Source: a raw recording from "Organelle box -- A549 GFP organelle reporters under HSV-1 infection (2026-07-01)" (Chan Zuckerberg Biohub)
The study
Live A549 human lung adenocarcinoma cells, each well carrying one GFP-tagged organelle marker, are filmed uninfected or infected with mCherry-tagged herpes simplex virus 1 (HSV-1) at MOI 3, on a spinning-disk confocal. With this marker there are 9 uninfected fields (well A1) and 16 infected fields (well B1).

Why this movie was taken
It is one uninfected control field from well A1, for comparison with infected fields; it was not chosen for what it shows. Top left: GFP-tagged NPM1, a nucleolus marker, as a maximum projection that may not span the cells' whole depth. Top right: label-free phase, one plane. Bottom left: the virus's mCherry channel, one plane. Bottom right: Hoechst (DNA), one plane. Seven frames, at 0, 3, 6, 9, 12, 15 and 18 h after virus was added to the infected wells; 0.351 µm per pixel. Cells can move, divide or detach unseen between frames. Fluorescence is reduced in size, shown at fixed contrast with gamma 0.7, and can saturate. Bleaching, drift and focus are uncorrected. Fields of one well may overlap and are not independent replicates.

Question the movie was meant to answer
Without virus, how do the NPM1 signal, nuclei, cell appearance and mCherry channel look over 18 h, and does anything change?

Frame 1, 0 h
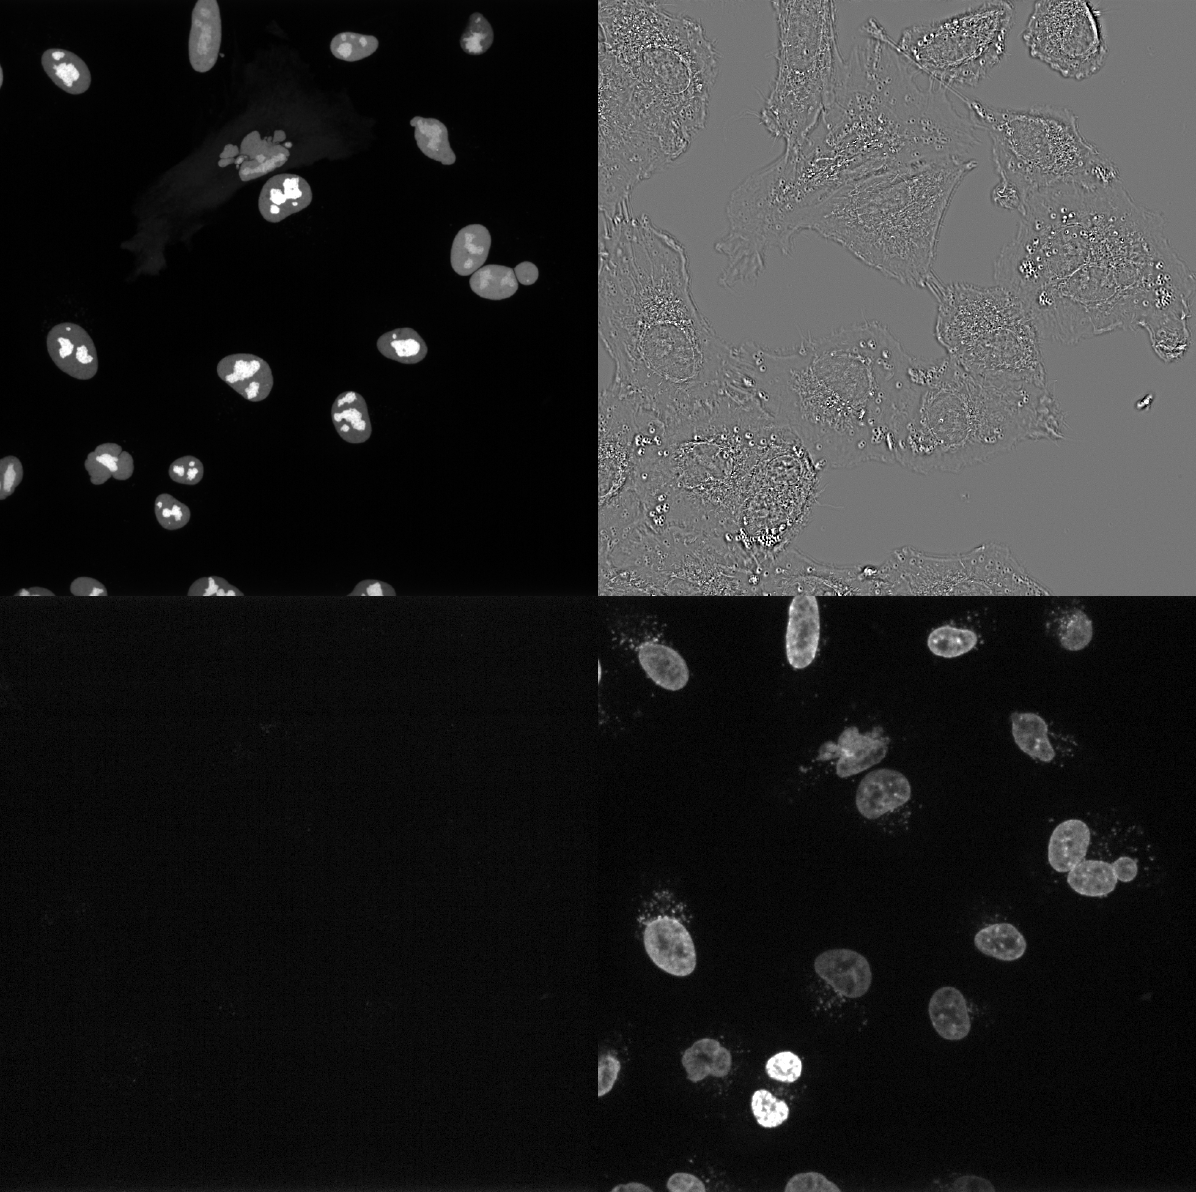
These A549 cells carry GFP-tagged NPM1, a protein of the nucleolus's outer granular component, where ribosomal subunits are assembled. Known work describes NPM1 as helping this layer condense like a liquid while exchanging with a nucleoplasmic pool, so its distribution depends on continued rRNA synthesis. HSV-1 is known to remodel the nucleus and disperse nucleolar proteins; this uninfected field tests how much nucleoli change without virus.

The cells are attached and spread, with visible lamellae and granular cytoplasm, and most nuclei look to be in interphase. NPM1 fills one to several irregular, lobed nucleoli over a weaker nucleoplasmic pool, as expected of active ribosome production. The population is already uneven: a touching pair of nuclei with a small satellite nucleus shows little nucleolar enrichment, and one fragmented, multilobed nucleus lies in a cell with faint NPM1 throughout its cytoplasm. That could reflect a faulty mitosis or a leaky nuclear envelope. Two small neighbouring nuclei have intense, clumped Hoechst but well-formed nucleoli; they may be recent daughters, or cells that retain more dye. Hoechst puncta beside many nuclei are probably dye in lysosomes. The mCherry channel is essentially dark, giving the virus-free background.

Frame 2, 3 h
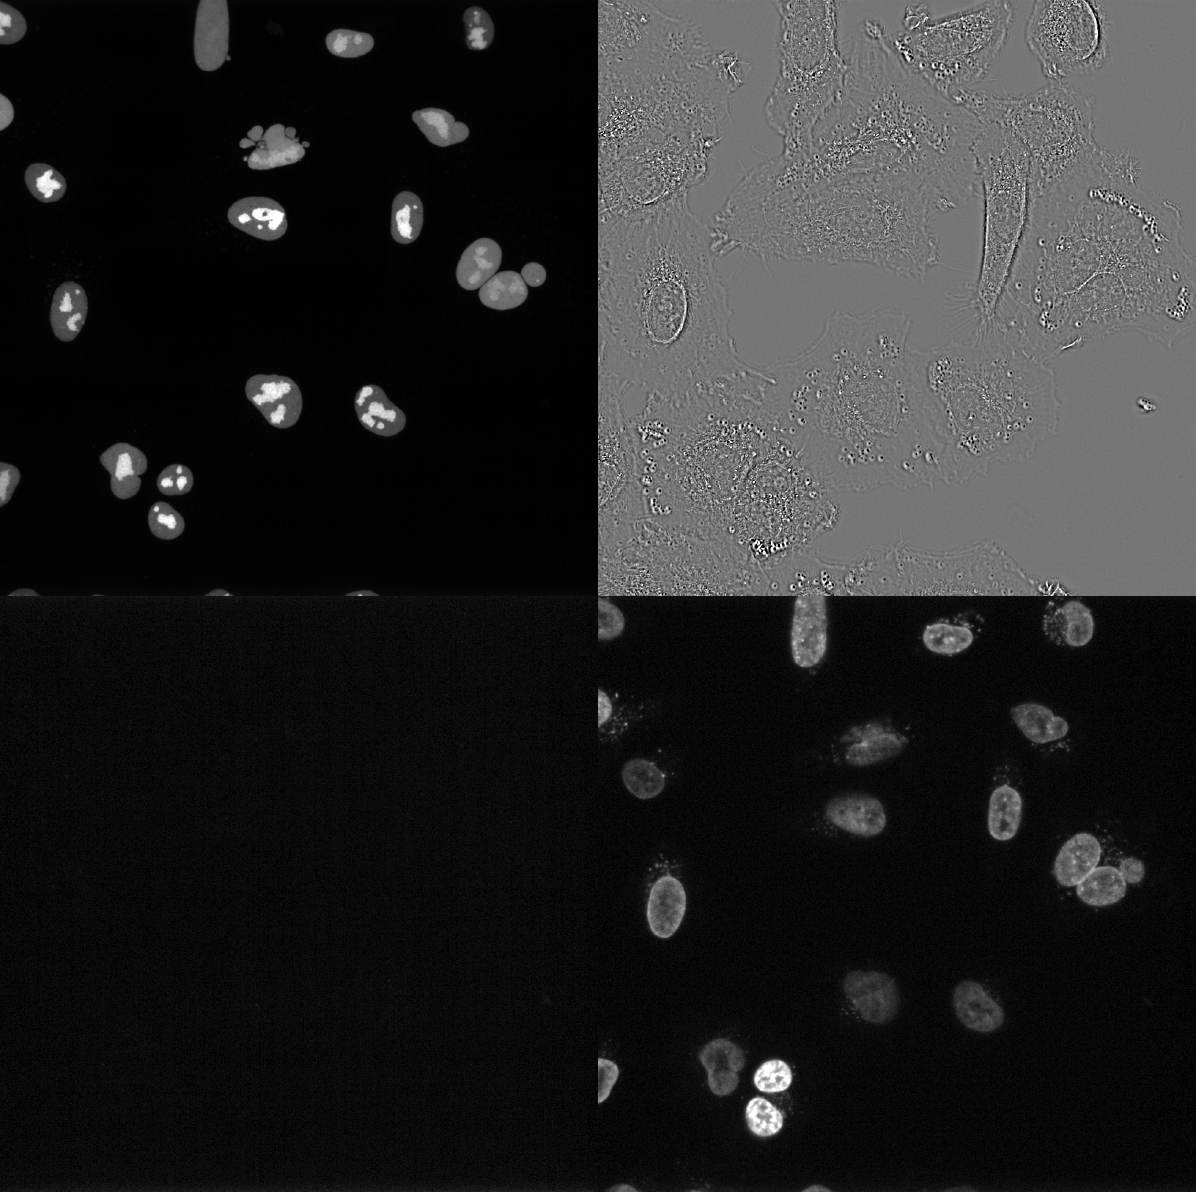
The cells keep active nucleoli while migrating and reshaping their nuclei, so considerable change occurs without virus. One cell appears to have crawled about 45 µm toward its neighbours and become narrow, leaving probable retraction fibres behind its rear edge; its likely nucleus still carries one large nucleolus and a small satellite.

The cell with the fragmented nucleus has lost its cytoplasmic NPM1 haze, although its lobes and the band of nucleolar NPM1 along one side persist. NPM1 was therefore probably re-imported, either after a temporary envelope rupture resealed or as the last step of leaving a faulty mitosis; protein turnover is also possible. The elongated nucleus at the field's edge has lost its weak nucleolar enrichment, leaving NPM1 nearly uniform. Its chromatin is not visibly condensed into chromosomes, so nucleolar stress or an early approach to mitosis are only guesses.

The paired, Hoechst-intense nuclei keep their clumped chromatin and well-formed nucleoli, which argues against progressing death. Most other nucleoli remain irregular and bright, and mCherry remains dark.

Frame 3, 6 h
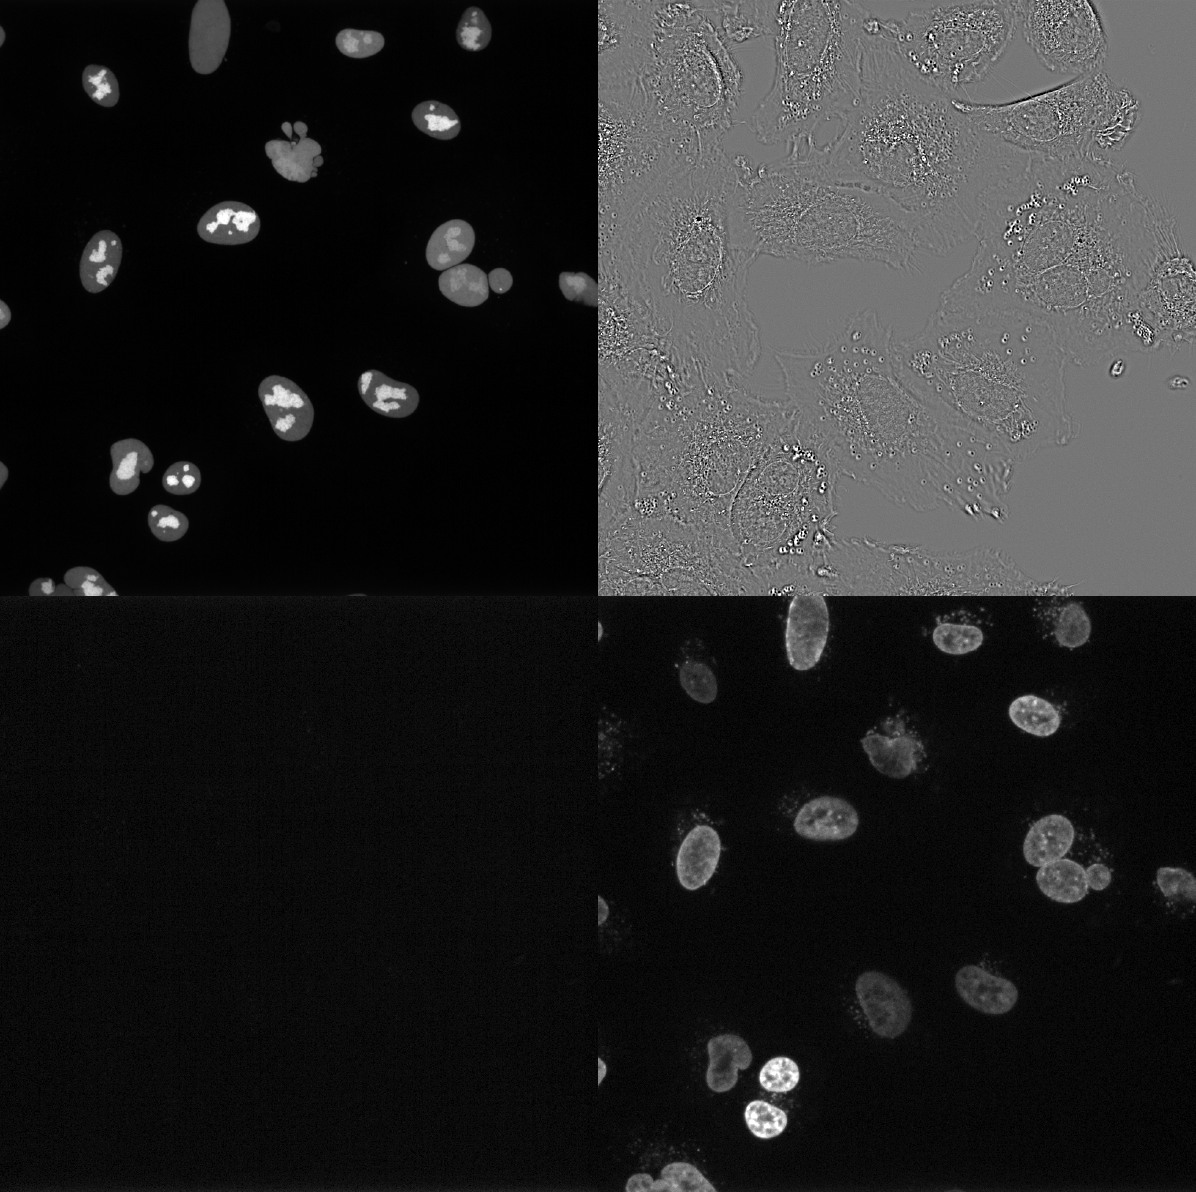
The cells remain motile while most keep their nucleoli, so the main change is rearrangement rather than nucleolar collapse. The narrow cell has left its former place, and the oval nucleus with a bright nucleolus near the upper cells is probably its own. Its lobed former neighbour may now be at the field's edge, but the 3 h gap leaves these identities uncertain.

The fragmented nucleus has fewer, rearranged lobes and has lost much of its nucleolar contrast, with NPM1 now almost even through its body. No cytoplasmic haze has returned, so a fresh large rupture is unlikely; reduced rRNA synthesis is one possible cause. The elongated nucleus also stays nearly uniform in NPM1, with no chromosome condensation, which weakens the idea that it was approaching mitosis.

The paired Hoechst-intense nuclei are little changed. No mitosis is visible, and mCherry stays dark, so these NPM1 losses occur without detectable virus.

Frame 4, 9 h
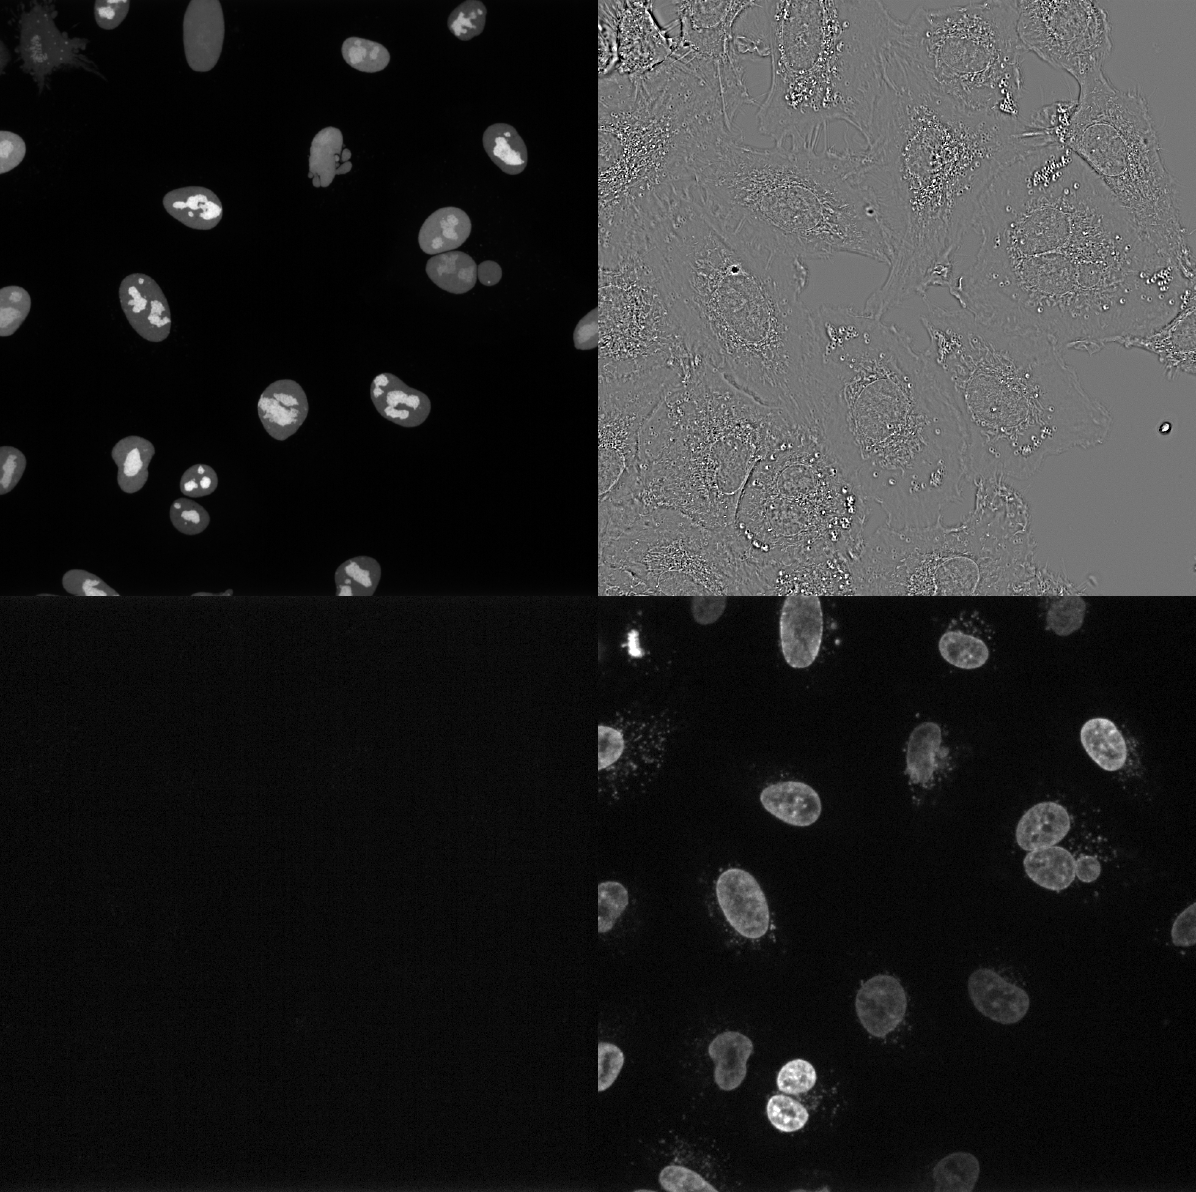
One cell near the upper corner of the field is probably finishing mitosis, the first division seen here. Its chromatin is a very bright Hoechst bar about 10 by 4 µm, which could pass for a metaphase plate, but NPM1 fits late anaphase or telophase better: a granular patch about twice as bright as the cytoplasm lies on the chromatin, and about ten bright droplets dot the cytoplasm. The cell edge is blebbed and tethered by retraction fibres, and a second hazy cell abuts it at the field's edge, probably its sister, with chromatin out of view. CDK1 is known to shut off rRNA synthesis in mitosis, with release on exit (PMC4449194). The patch is probably NPM1 returning to the chromosome surface, where nucleolar proteins are known to gather (PMC4032110), and starting prenucleolar bodies; the droplets resemble nucleolus-derived foci.

Elsewhere, cells keep migrating with bright nucleoli. One nucleus has rounded and its nucleolar masses lie closer together, through partial fusion or nuclear rotation. In the touching pair, one nucleus and its satellite have lost about a third of their NPM1 while the partner held steady, perhaps from impaired import or a leak in those two. The fragmented and elongated nuclei keep nearly even NPM1 without mitotic chromatin, a different state. The Hoechst-intense nuclei now touch within what looks like one cell outline, so binucleation is plausible. mCherry remains dark.

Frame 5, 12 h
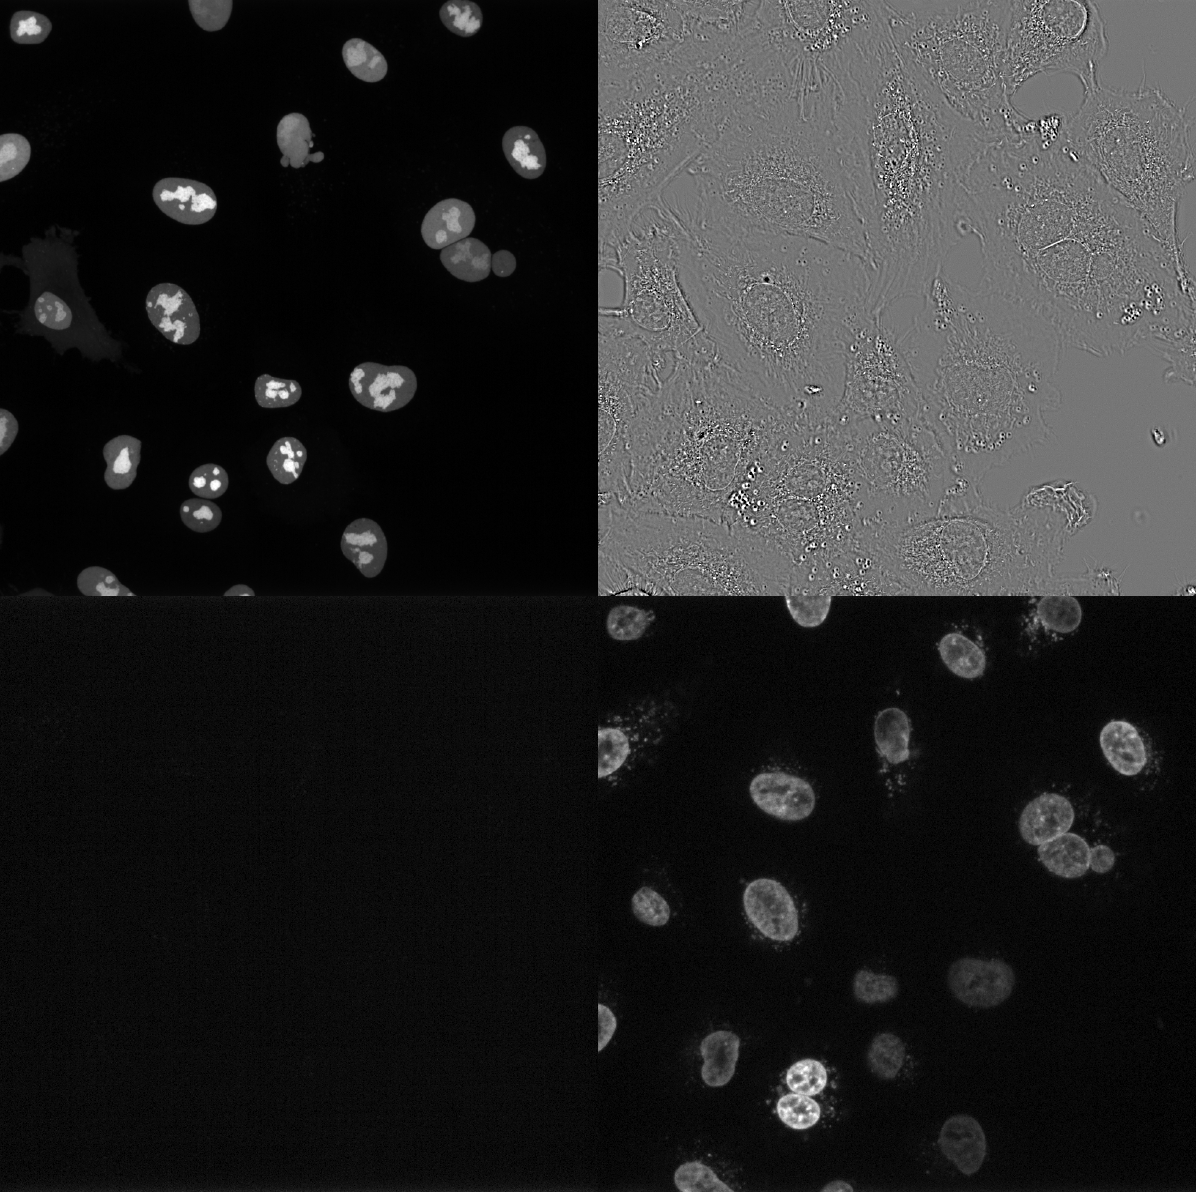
At least one more cell has probably divided, and its daughters have already rebuilt nucleoli. Where the nucleus with the closely packed nucleoli lay, there are now two smaller nuclei, about 140 and 160 µm² against roughly 270 µm² before, with similar weak Hoechst, in two small neighbouring cells. Each holds several bright NPM1 bodies plus tiny foci, fitting early G1, when small prenucleolar bodies are known to feed material into reforming nucleoli. The 9 h rounding of that nucleus may therefore have been preparation for mitosis.

At the field's edge, a small nucleus with several modest nucleoli now sits in a cell with faint cytoplasmic NPM1. It may be a daughter still re-importing NPM1; the edge nucleus seen there at 9 h is a possible parent, but envelope rupture could look similar.

The dividing cell of 9 h has also probably become interphase: its bar, NPM1 haze and droplets are gone, and close by lies a small nucleus of about 125 µm² with one compact, lobed nucleolus. Its Hoechst is brighter than that of the neighbour nucleus seen there at 9 h, which favours a daughter, although a cell moving in cannot be excluded. The fragmented nucleus keeps nearly even NPM1, the Hoechst-intense pair is stable and mCherry remains dark.

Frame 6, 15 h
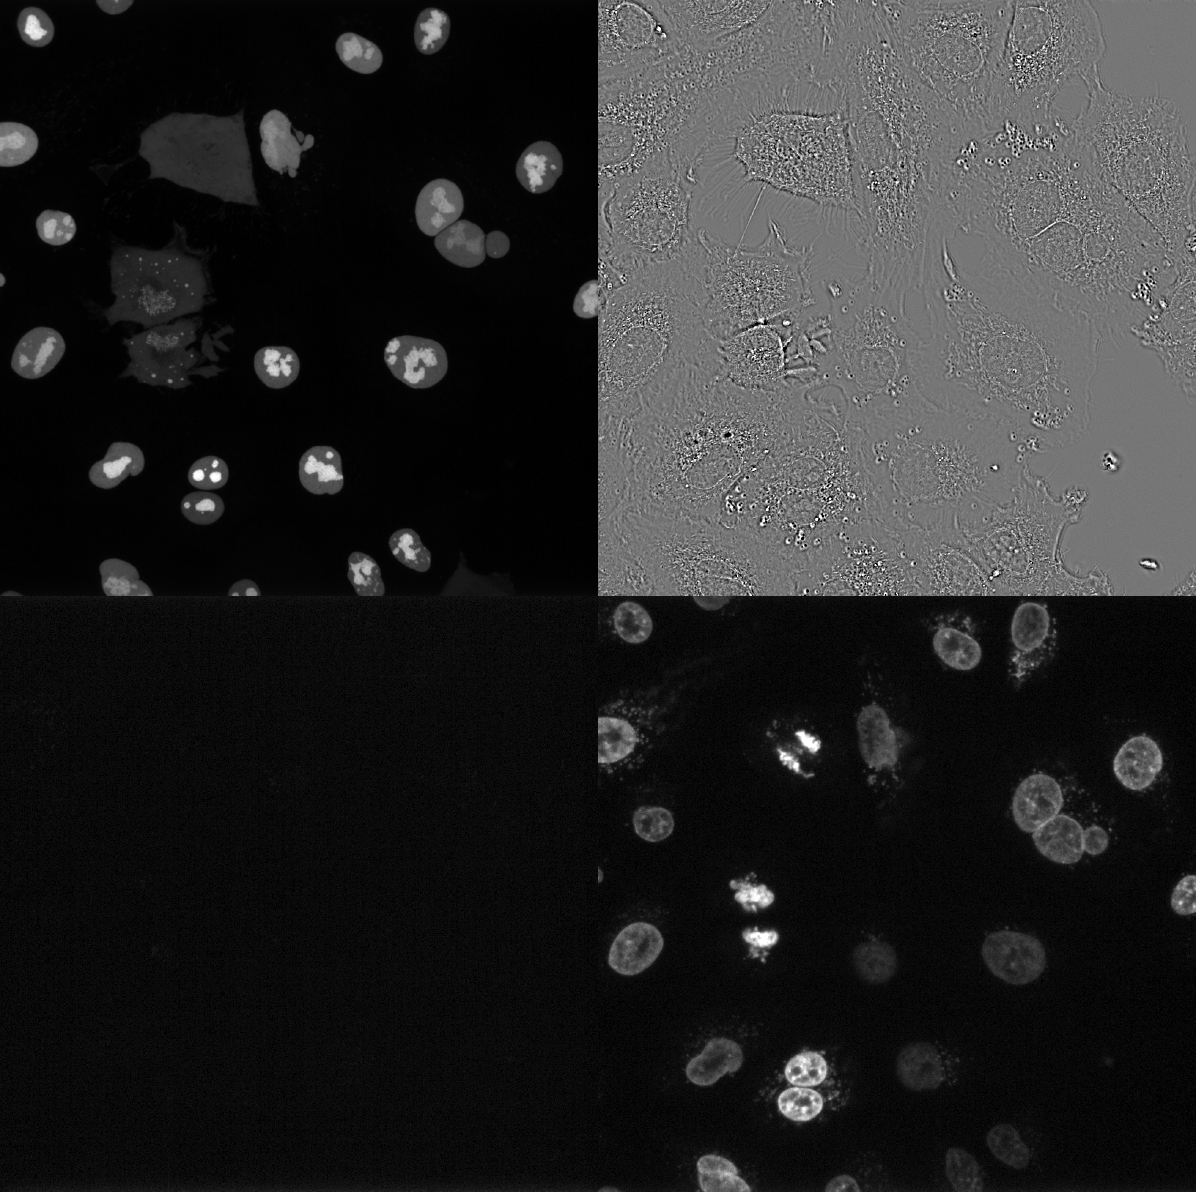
Two cells are caught dividing, displaying the mitotic nucleolar cycle. One, tethered by retraction fibres, has NPM1 spread evenly through the cell, with no visible enrichment on its two dense Hoechst masses about 10 µm apart, fitting anaphase. Two abutting daughter cells nearby are further along, in telophase or cytokinesis: their chromatin masses are compact and about 15 µm apart, and NPM1 forms a granular patch at each plus bright cytoplasmic droplets. Because the anaphase cell has neither, NPM1 seems to gather on chromatin late in division here, probably as chromosome coating and early prenucleolar bodies; the droplets resemble nucleolus-derived foci, known to disperse as NPM1 is re-imported. The two nuclei with large nucleoli nearby at 12 h are likely parents, so disassembly took under 3 h.

A third division has probably finished near the lower edge, where two small, weakly Hoechst-stained nuclei with bright nucleoli and many tiny NPM1 foci replace one. Beside them a cell with NPM1 through its cytoplasm has entered the field's edge, its nucleus out of view, so mitosis and a leaky envelope both remain possible. The hazy edge cell of 12 h may now be the haze-free nucleus with fuller nucleoli nearby, which favours a re-importing daughter. The Hoechst-intense pair is stable, and mCherry remains dark.

